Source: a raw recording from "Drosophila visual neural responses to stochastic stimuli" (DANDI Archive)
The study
The authors altered ion channel expression in single cell types of the Drosophila motion-detection circuit, to ask how the timing of excitatory and inhibitory inputs to the direction-selective T4 and T5 cells sets the speed tuning of motion detection. Neurons in the optic lobe of living flies were imaged by two-photon microscopy during visual stimulation.

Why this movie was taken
It is one of many recordings, from a female control fly with no manipulation listed (Tm3_ArcLD); other flies carry RNAi against the calcium channel cacophony in Tm3. Tm3 neurons, medulla inputs that excite T4, express the voltage indicator ArcLight, which dims slightly on depolarisation. One grey panel shows fluorescence (930 nm excitation). The excerpt covers raw frames 2521-3300 of 10060, 4 averaged per frame: 195 frames, about 0.31 s apart, 0-59.69 s of clip time, assuming 13 Hz (the series header says 3 Hz, taken to be an error). Stimulus content and timing are not stored; scale is not recorded. Frames appear already motion-corrected (black margins or jumps possible), are smoothed by 1 px and shown at fixed contrast, gamma 0.8. Bleaching is uncorrected. Stripes or uniform flicker are probably stray stimulus light; voltage signals may be too small to see. The clip was not chosen for its content.

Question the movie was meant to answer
Does the ArcLight fluorescence of Tm3 neurons change over time while a control fly is in a visual stimulation session, and if so where and how?

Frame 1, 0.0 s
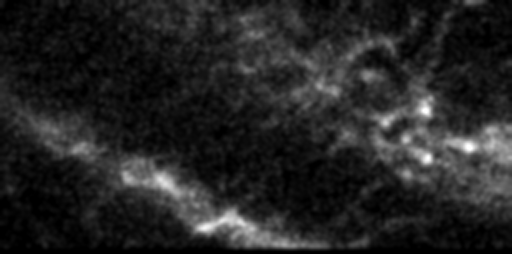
Tm3 neurons carry brightness-increment (ON) signals through the optic lobe of this living fly. From other work, light inhibits the lamina cell L1 and lowers the glutamate reaching Tm3 dendrites, and Tm3 responds with an ON signal. That sign change is shared among synapses: both the glutamate-gated chloride channel GluClα and GABA receptors contribute, and cells downstream of L1 keep responding when they alone lose GluClα (PMC6845231). Tm3 is cholinergic, with release sites in medulla and lobula (PMC5413067), and in the deep medulla it contacts T4 dendrites. T4 weighs this input against differently timed excitation and inhibition to detect direction. Calcium channels such as cacophony could influence both Tm3's voltage time course and its transmitter release. This control fly supplies a baseline for Tm3 cacophony knockdown.

ArcLight sits in the Tm3 membrane, so membrane-dense arbors and terminals stand out. A continuous, uneven band of labelled processes is probably many neighbouring columns' arbors merging within one neuropil layer. Opposite it, bright swellings joined by thin neurites look like varicosities or terminal branches, next to a denser labelled patch; fainter neurites lie beyond. Without a scale or landmarks, I cannot assign medulla or lobula layers.

The cells show well-expressed arbors, but their voltage state is unreadable from one frame, since local brightness also reflects membrane density, expression and focus. A brief dimming of these processes relative to their own baseline would suggest depolarisation.

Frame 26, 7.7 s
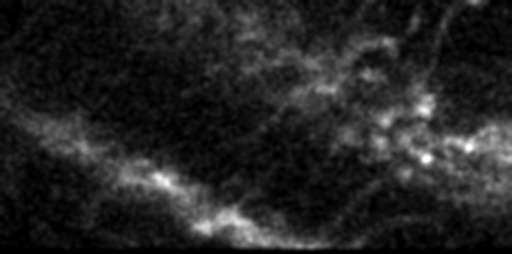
The Tm3 neurons show no resolvable voltage event over these 7.7 s: neither the continuous band of arbors nor the varicosity cluster dims and recovers in step. Individual swellings sharpen, blur or appear to merge with their neighbours from one sample to the next, then largely return. Neighbouring swellings do this independently, as photon noise would, so neither local depolarisation nor remodelling of terminals is needed.

This does not mean the cells are silent. In other work, Tm3 responds to light increments with transient signals (PMC6845231), and a brief depolarisation may dim ArcLight by only a few percent. Columns seeing different parts of a stimulus could also respond at different times, so their signals would cancel across the merged band.

Thin neurites cross the dark gap between the varicosities and the band. They look broken in single samples but stay above the background along fixed paths, so they are real, stable processes. They are possibly axons or branches linking the two labelled zones, though this plane does not show any of them joining both.

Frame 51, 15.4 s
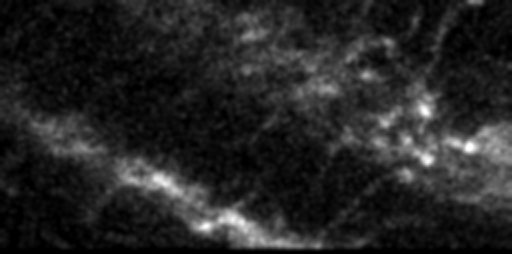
Tm3 neurons again show no resolvable voltage change. The brightest varicosities keep their positions and approximate brightness, and the arbor band shows no coordinated dimming and recovery. The dense patch beside the varicosities shifts between grainy and smoother, but this is no larger than the flicker between samples, so it probably reflects noise rather than membrane potential.

Timing probably hides some activity. In other work, Tm3 responds transiently to light increments (PMC6845231), and ArcLight follows voltage with time constants of about 10 and 50 ms (PMC3842285). Averaging over about 0.3 s would dilute a brief dimming, especially one already only a few percent deep. A large, sustained depolarisation shared by all the labelled cells looks unlikely here, but brief or column-specific responses remain possible.

One thin neurite below the varicosities reappears along the same path toward the band, notably at 11.7 and 15.4 s. That supports a real, stable process, though whether it joins the two zones remains unproven.

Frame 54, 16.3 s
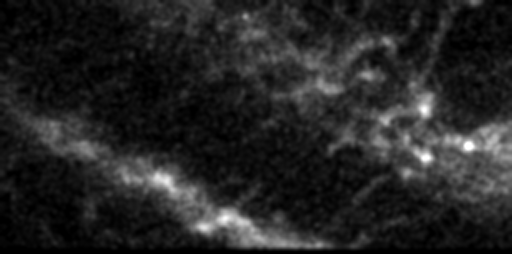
Tm3 neurons show no resolvable voltage event over this second. The three brightest varicosities stay bright and in place, and the arbor band does not dim and recover as a unit. The thin link between the uppermost bright varicosity and its dimmer neighbour looks broken at 15.4 s and continuous from 15.7 s, while the lower part of the neurite reaching toward the band is hard to see at 16.3 s. The total signal along both paths stays within its ordinary scatter at these times, so noise in thin, dim branches is the likeliest cause. Growth or retraction this fast is very unlikely, and no common change marks a focal shift.

The link suggests that these two swellings sit on one neurite, like beads along a single Tm3 branch, although overlapping branches of neighbouring cells could look the same. If they do share a branch, their voltages would probably be closely coupled, so genuine signals there should appear together.

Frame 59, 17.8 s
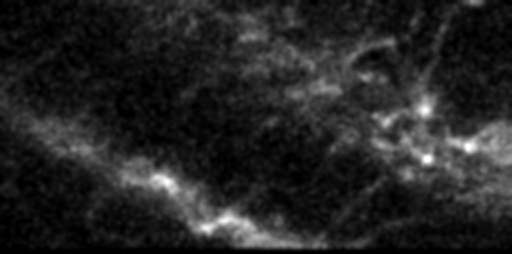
Tm3 neurons still show no resolvable voltage event, but their wiring becomes clearer. The thin neurite below the varicosities can be followed at 16.6 s, and again from 17.2 to 17.8 s, almost to the arbor band. A second fine process approaches nearby, where the band runs out of the recorded field, so any junction between them may lie outside this view. This strengthens the suspicion that labelled processes bridge the two zones. They are possibly Tm3 axons or branches that carry voltage changes between arbors and terminals, though crossing neurites from different cells remain possible.

The neurite is broken again at 16.9 s, when a short spur on the band is clearer, and the spur is weaker by 17.8 s. The link between the two upper swellings also dips at 16.9 s and returns. All these changes stay within the scatter of such dim branches and do not move together, so noise explains them better than growth, depolarisation or the brain moving through focus.

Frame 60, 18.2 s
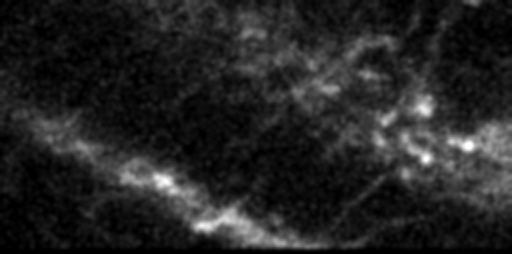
Tm3 neurons show no resolvable voltage event in this 0.3 s step. The uppermost bright varicosity looks broader and lumpier, with a small second spot beside its core, but its total signal is unchanged and its core is only slightly less concentrated than usual. The other two bright varicosities hold their brightness. Noise redistributing light within a small structure is enough to explain this, whereas depolarisation should lower the total. The fine process rising above this swelling also looks weaker, which one sample cannot separate from noise.

The long neurite toward the arbor band persists, as does the second process approaching the band where it leaves the field, adding support for stable labelled neurites between the zones. The band's short spur is visible alongside the long neurite, so the two do not simply alternate with focus.

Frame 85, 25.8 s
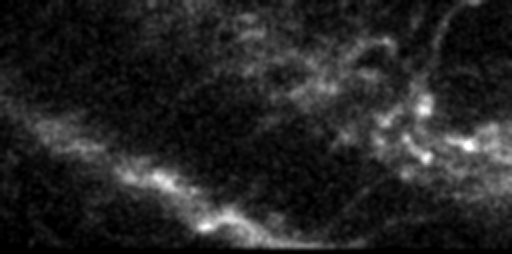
Tm3 neurons show no resolvable voltage event over these 7.6 s. The arbor band and the three brightest varicosities stay bright, with no shared dimming and recovery. Nor do they bleach: the band is if anything slightly brighter than in the first 8 s, and the varicosity beside the dense patch is about 4% brighter. A gain confined mainly to one swelling probably reflects slow drift of the tissue relative to the focal plane; a slow hyperpolarisation there cannot be excluded. A large, sustained depolarisation shared by the labelled cells still looks unlikely, while brief responses could be lost in the averaging.

The uppermost varicosity has a compact core at 19.4 s, so its broader look at 18.2 s was passing. The process rising from its vicinity persists throughout and by 25.8 s can be followed to a bright spot at the edge of the field. It is possibly the neurite supplying this swelling, though a passing process could look the same.

The two neurites toward the band keep unchanged paths, fading only within the noise of dim branches. A thin neck joins the lower bright varicosity to a smaller neighbour, weakens at 22.2 s, then reappears, again suggesting beads on one branch rather than remodelling.

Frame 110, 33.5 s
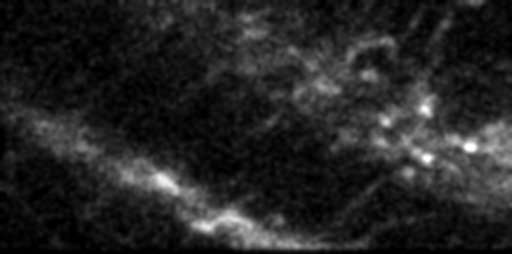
Tm3 neurons show no resolvable voltage event over these 7.7 s: the three brightest varicosities and the arbor band keep roughly their brightness, with no shared dimming and recovery. One small swelling beneath the lower bright varicosity looks diffuse at 28.3 s and faint at 29.5 s, before it is compact again by 33.5 s. These are separate dips of about 8 and 14%, and the swelling is back at its average at 29.2 s, so this is not one slow fade. The swelling's signal commonly scatters by about 7% between samples, so noise is the simplest explanation, and its bright neighbour does not follow it.

The neck linking the lower bright varicosity to its smaller neighbour looks shorter by 33.5 s, probably for the same reason, since it has weakened and returned before.

A second fine process, roughly parallel to the one rising above the uppermost varicosity, appears repeatedly, for instance from 29.5 s. Tm3 cells repeat across columns, so these are possibly neurites of neighbouring cells, though two branches of one cell could look the same.

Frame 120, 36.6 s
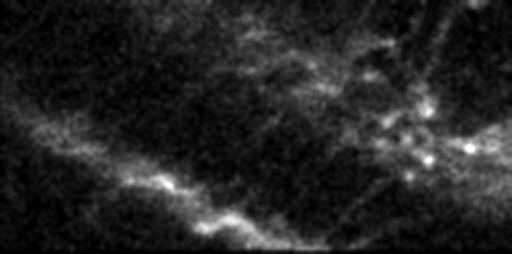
Tm3 neurons show no resolvable voltage event over these 3.1 s. The arbor band does not dim and recover as a unit. Among the varicosities, the one beside the dense patch and the lower bright one are each about 7% weak at 34.2 s, and the lower one again at 36.0 s, but each recovers and the uppermost one does not join them. Single-sample dips like these are no larger than the flicker and cannot be read as local depolarisations.

The long neurite from the band gains a likely destination. At 34.2 and 35.1 s it can be followed almost into the small swelling beneath the lower bright varicosity, which then looks drawn out along the same line; by 36.6 s the swelling is a compact spot again. The swelling is possibly a bead on this neurite, so the labelled branch may physically link arbors to varicosities, though a neurite passing beneath would look similar. The swelling's changing outline needs no more than noise in a small, dim structure.

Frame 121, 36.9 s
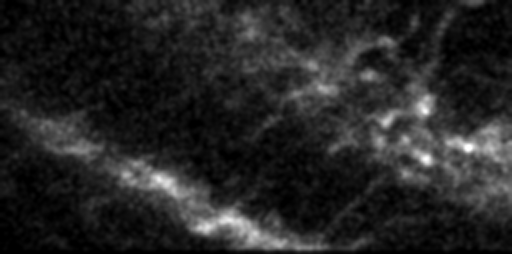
Tm3 neurons show no resolvable voltage event in this 0.3 s step. The small swelling beneath the lower bright varicosity goes from a compact spot to a more diffuse patch, while the three brightest varicosities and the arbor band stay bright, varying by no more than about 6%. The varicosities shift sideways together by a tiny amount, about twice the usual step, so the brain probably moved slightly. Sideways motion alone would not fade one swelling, so noise remains the likelier cause of its blur.

Among the fainter neurites, one oblique process can be followed further into the dark gap, and the link from the uppermost varicosity to its dimmer neighbour looks a little stronger. These small gains are within the scatter of such thin branches and do not indicate outgrowth. The long neurite from the band still approaches the varicosities, but with the small swelling blurred, this view adds no support for their being joined.

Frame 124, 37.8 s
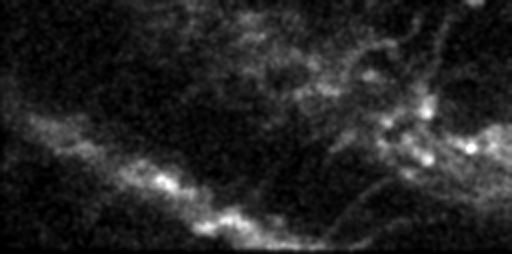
Tm3 neurons show no resolvable voltage event over this 0.9 s: the three brightest varicosities and the arbor band keep roughly their brightness, with no shared dimming. The small swelling beneath the lower bright varicosity is compact again by 37.2 s, softens at 37.5 s and is compact at 37.8 s, so its blur at 36.9 s was flicker, not a local response.

The wiring is clearer. By 37.8 s the long neurite rises from beside the band as a smooth, nearly continuous curve almost to that swelling, strengthening the idea that the swelling is a bead on it, though a neurite passing beneath is still possible. The second process can be followed from 37.2 s toward the lower margin of the dense patch. The two approach each other only where the band leaves the recorded field, so whether they share an origin, in one branching cell or in neighbouring Tm3 cells, cannot be seen.

The oblique process among the fainter neurites is less clear, and the link between the upper swellings weakens. Both changes are within noise and point to neither growth nor retraction.

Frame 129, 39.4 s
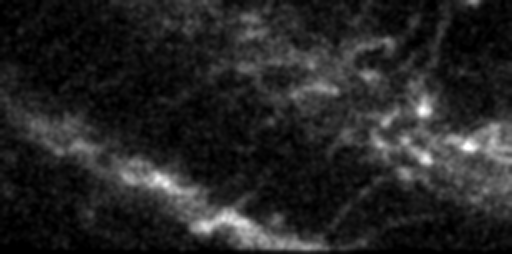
Tm3 neurons show no resolvable voltage event over this 1.6 s: the arbor band and the three brightest varicosities fluctuate slightly but never dim and recover together. The small swelling beneath the lower bright varicosity is compact until 38.5 s, then dips by about 12 and 18% at 38.8 and 39.1 s; by 39.4 s it still looks diffuse, but its total signal is back to average. Two low samples in a row are slightly unusual for this swelling, whose signal commonly scatters by about 7%, but its bright neighbour barely changes and nothing ties the dip to a stimulus. I read it as noise, with a brief local depolarisation not excluded.

The short spur on the arbor band, weak at 37.8 s, is clear at 38.2 s and again at 39.1–39.4 s along the same line into the dark gap. It is probably a stable side branch, and its visibility alongside the long neurite again argues against simple alternation.

The dense patch shows fine strands at 38.2 and 39.4 s, suggesting closely packed neurites rather than one large structure, though noise could mimic some of this texture.

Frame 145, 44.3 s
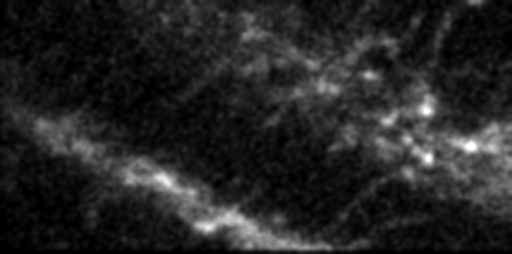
Tm3 neurons show no resolvable voltage event over these 4.9 s: the three brightest varicosities and the arbor band fluctuate slightly but never dim and recover together. The small swelling beneath the lower bright varicosity is compact and about 14% bright at 40.3 s, diffuse by 41.8 s and ragged but bright at 43.4 s. Its outline and total signal do not change together in any consistent way, which favours noise over local depolarisation.

The fainter neurites send at least two oblique processes into the dark gap, seen in pieces at 40.9 and 42.8 s and clearest at 44.3 s. They run roughly parallel to the arbor band's spur, and all cross the gap steeply relative to the band. That fits repeated columnar Tm3 axons running across a layer of arbors, although none can be traced the whole way. The long neurite again approaches the small swelling at 42.8–44.3 s, supporting a stable branch there.

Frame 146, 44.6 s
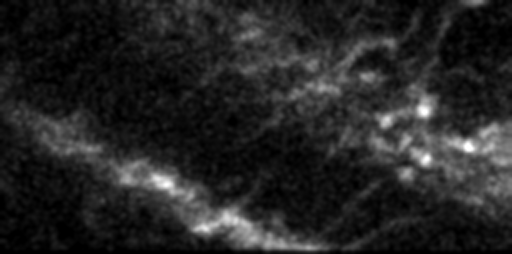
Tm3 neurons show no resolvable voltage event in this 0.3 s step. The arbor band has an isolated low sample, about 3% down, while the uppermost varicosity is about 9% up and the other two bright ones hold. A single sample of this size is within the band's scatter, and a depolarisation shared by the cells should dim both zones, so it cannot be read as a response. The three varicosities shift sideways together by a tiny amount, so the brain probably moved slightly.

The process above the uppermost varicosity can be followed almost unbroken from the bright spot at the field's edge to near that swelling, which supports it as a candidate supplying neurite. Its parallel partner instead seems to meet the arched branch among the fainter neurites, so the two probably serve different arbors, perhaps of neighbouring Tm3 cells. The second process near the band curves toward the dense patch's lower margin, and the band's spur again reaches into the gap. These follow earlier paths, so they are stable branches, not outgrowth.

The neck beside the lower bright varicosity looks broken while its smaller neighbour is elongated, probably from noise.

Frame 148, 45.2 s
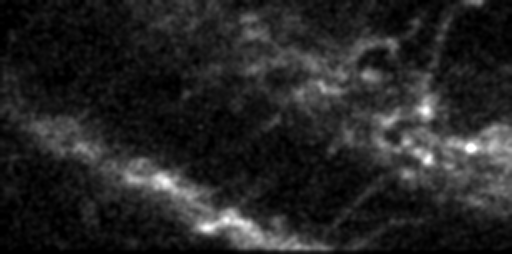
Tm3 neurons show no resolvable voltage event over this 0.6 s: the arbor band stays bright, and the varicosities never dim and recover together. The uppermost one is broader and about 9% weaker at 44.9 s, then compact and average again by 45.2 s, while the other two bright ones hold steady. A dip lasting one sample in one swelling cannot be told from noise.

The fine branches also vary separately. Beside the lower bright varicosity, the elongated neighbour becomes a compact spot, so the swellings again resemble beads in a row, supporting a fixed branch rather than remodelling. The dimmer neighbour of the uppermost varicosity becomes a streak as their link weakens. The oblique process in the dark gap looks shorter, yet the long neurite is a smooth curve toward the small swelling. Because these gains and losses are unrelated to one another, photon noise on stable neurites explains them better than any common change.

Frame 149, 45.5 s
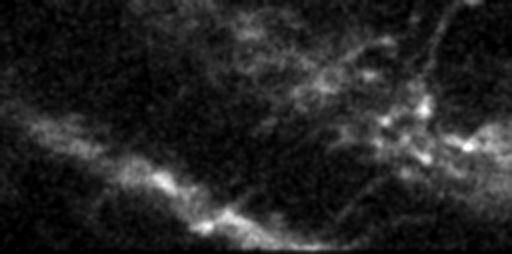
Tm3 neurons show no resolvable voltage event in this 0.3 s step: the arbor band and two of the three brightest varicosities hold, while the lower bright one is about 10% weak in this single sample, within twice its usual scatter. The varicosities move sideways together by a tiny amount, one of several such steps around this time, so the brain was probably moving slightly.

The dimmer neighbour of the uppermost varicosity, a streak at 45.2 s, is a compact spot again, with only a faint link between them. The smaller neighbour of the lower bright varicosity does the reverse, merging into a tapering tail. The varicosity beside the dense patch has a clear arm pointing toward the cluster, suggesting that it too sits along a neurite, though overlapping branches could look the same. Terminals could not remodel this fast, and depolarisation would not reshape them in opposite ways; noise is enough.

The process above the uppermost varicosity is easy to follow, and the band's spur lies on its old path, both supporting fixed branches.

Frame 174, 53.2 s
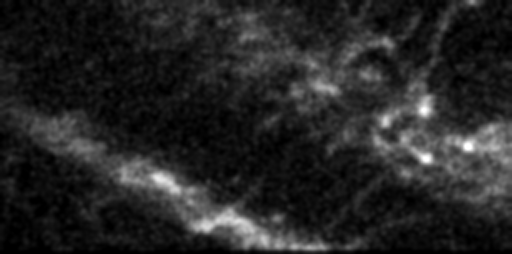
Tm3 neurons show no resolvable voltage event over these 7.7 s. The three brightest varicosities and the arbor band stay bright, and the uppermost varicosity, about 5% weak and broader at 52.0 s, has recovered by 53.2 s. The swelling beneath the arched branch looks dimmer and more diffuse at 53.2 s, by about 6% in that sample, which is within its ordinary scatter and no evidence of depolarisation.

The link between the uppermost varicosity and its dimmer neighbour is often visible here, as it was earlier, which supports a shared branch. At 53.2 s that neighbour also seems to trail toward the smaller swellings, and at 49.2 s these line up toward the lower bright varicosity, but single samples cannot show one continuous chain. Several short beaded branches, perhaps from different Tm3 cells, are equally plausible.

The parallel process again approaches the arched branch, most clearly at 50.8 s, supporting its separate destination.

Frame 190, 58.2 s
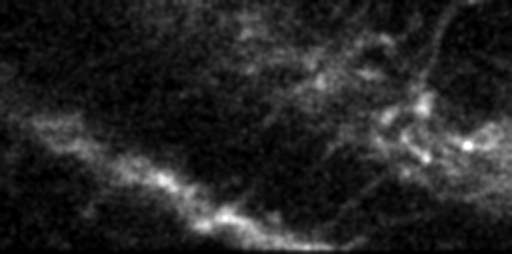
The varicosity cluster dims as a group from about 54.5 s, by roughly 3% overall and about 4% in both the uppermost and lower bright varicosities, and stays low to the end of this interval. The arbor band, the fainter neurites, the dense patch and the varicosity beside it do not follow. Unlike single-sample flicker, this lasts over 3 s and exceeds the noise, and the two bright swellings dim without visibly spreading. It could be a local, sustained Tm3 depolarisation. However, the lower bright varicosity's smaller neighbour is about 9% brighter over the same period, and gains lie beside losses within the cluster, which fits a slight tilt or focal drift of the tissue at least as well. Without stimulus timing I cannot decide.

At 58.2 s the uppermost varicosity also loses its sharp core and the lower one is about 12% weak, one noisy sample on top of the lower level.

The uppermost varicosity and its dimmer neighbour are joined by a smooth arch at 54.2 s, the best single view yet of one branch, although the link thins afterwards. At 57.2 s the parallel process curves almost continuously into the arched branch, strengthening the case for its separate destination.

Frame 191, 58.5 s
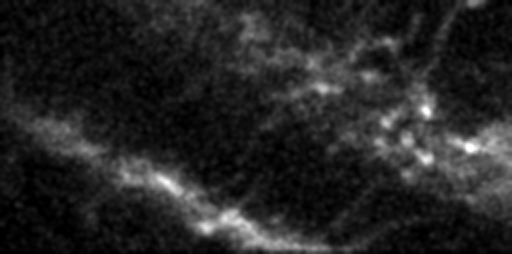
Tm3 neurons show no new voltage event in this 0.3 s step: the arbor band and the three brightest varicosities stay bright, with the cluster as a whole still slightly below its level before 54.5 s. The uppermost varicosity has regained its compact core, so its broadening at 58.2 s was passing. The labelled structures jump sideways together by the largest amount seen so far, still well under a varicosity's width, so the brain probably moved.

The neck from the lower bright varicosity, continuous to its smaller neighbour at 58.2 s, is now weak, leaving that neighbour as a separate round bead, and the link between the two upper swellings is fainter. Meanwhile the second process near the band can be followed as a smooth curve toward the dense patch's lower margin, along its earlier path. Stable neurites sampled noisily during this movement explain these changes better than remodelling. A loop-like outline in the dense patch has also dissolved, so it was probably not one discrete structure.

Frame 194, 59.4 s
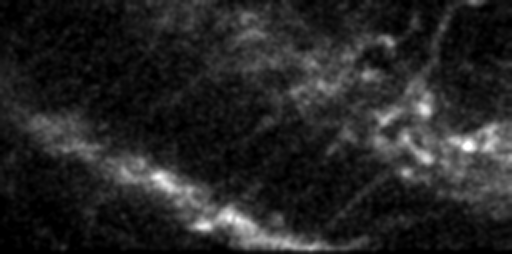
Tm3 neurons end the clip with no clear voltage event in this last second: the arbor band and the varicosity beside the dense patch stay bright. The lower bright varicosity is about 12% weak at 59.4 s, as it merges with its smaller neighbour into one bar. It was near average a sample earlier, so noise explains this better than depolarisation, and the visible neck again suggests two beads on one fixed branch.

The uppermost varicosity's dimmer neighbour is a streak at 59.4 s that points toward the base of the process above. A fork there could supply both swellings, but the direct link between the two swellings has been the more consistent connection. The long neurite again runs almost to the small swelling, which is compact.

Over the minute, a large, sustained depolarisation shared by all these cells looks unlikely. The cluster's small lasting dip since 54.5 s remains ambiguous, and the lower bright varicosity and its neighbour have drifted in opposite directions, as slow movement through focus would produce. Brief ON responses of a few percent, or responses differing between columns, remain untested without stimulus timing to align and average them.

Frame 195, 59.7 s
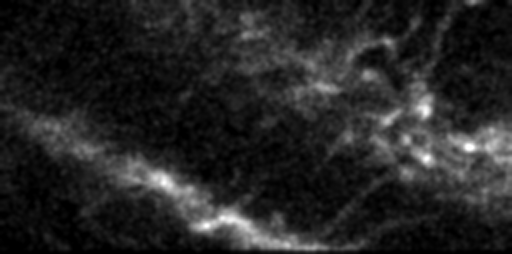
Tm3 neurons show no resolvable voltage event in this last 0.3 s step: the arbor band and the varicosity beside the dense patch stay bright. The lower bright varicosity, about 12% weak at 59.4 s, has its sharp core and average brightness back as the bar separates into two beads again, so that dip was passing noise rather than depolarisation. The small swelling beneath it looks softer, by an amount within its usual scatter.

The second process near the band curves smoothly toward the dense patch's lower margin, and the arched branch is almost continuous with its parallel process. Both follow their earlier paths, which supports stable neurites whose visibility varies with noise. The streak beside the uppermost varicosity still points toward the process above but stops short of it, so a fork there remains unproven.

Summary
Tm3 neurons are columnar medulla cells that carry light-increment signals. From other work, light lowers the glutamate that L1 releases onto Tm3, glutamatergic and GABAergic inhibition together shape its ON response (PMC6845231), and its cholinergic terminals contact T4, which compares differently timed inputs to detect direction. ArcLight in the Tm3 membrane should dim slightly with each depolarisation.

From 0 to 59.7 s, the arbor band and the three brightest varicosities kept their places and roughly their brightness. Sample-to-sample blurring, fading and reappearance of swellings and thin neurites was independent from one structure to the next and no larger than photon noise. Slower changes did occur. The band brightened by about 3% and the varicosity beside the dense patch by about 6%, while the lower bright varicosity lost about 6%. Such opposite drifts suggest slow movement through focus, not bleaching or shared voltage. From about 54.5 s the varicosity cluster dimmed by about 3%, and its two brightest members by about 4%, for several seconds. Averaged over the minute, the fine neurites kept fixed paths, so the branches are stable.

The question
The movie answers this partly. Tm3 fluorescence changes over time, but no change can be assigned to membrane voltage. The best candidate is the cluster's dimming from 54.5 s, absent from the band, the dense patch and the varicosity beside it. It could be a local sustained depolarisation, but a neighbouring swelling brightened meanwhile, so tissue drift is at least as likely. The band showed no convincing dip: one of 3% lasting about 1.5 s would probably have stood out, whereas one of 2–3% in a single 0.3 s sample usually would not. A large, sustained depolarisation shared by the labelled cells is therefore unlikely, but Tm3 need not have been silent: brief responses, or ones out of step between columns, could be missed. Without stimulus timing, responses cannot be aligned and averaged, and one control fly says nothing about cacophony knockdown.

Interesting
1. Several roughly parallel thin processes cross or enter the dark gap along the band, besides the two clearest near the edge of the field (18.2, 37.8, 59.7 s). This repetition fits columnar axons; Tm axons from other work cross between medulla and lobula in bundles (PMC6797552). I am confident they are stable, but less sure they join the two zones, or that the two zones are medulla and lobula. Single-cell labelling with a z-stack would test this.

2. Neighbouring swellings share necks, notably the lower bright pair (59.4 s) and, more weakly, the upper pair (54.2 s), suggesting beaded terminal branches. Confidence is moderate for the lower pair and low for one branch serving the cluster. Super-resolution imaging with tagged Bruchpilot and cacophony would show whether the beads are release sites.

3. Two roughly parallel processes seem to serve different arbors, one joining the arched branch and the other reaching the uppermost varicosity (44.6, 57.2 s). They may belong to neighbouring columns. Confidence is moderate for the separate paths and low for the cells; multicolour labelling, then local light flashes, could test identity and response timing.

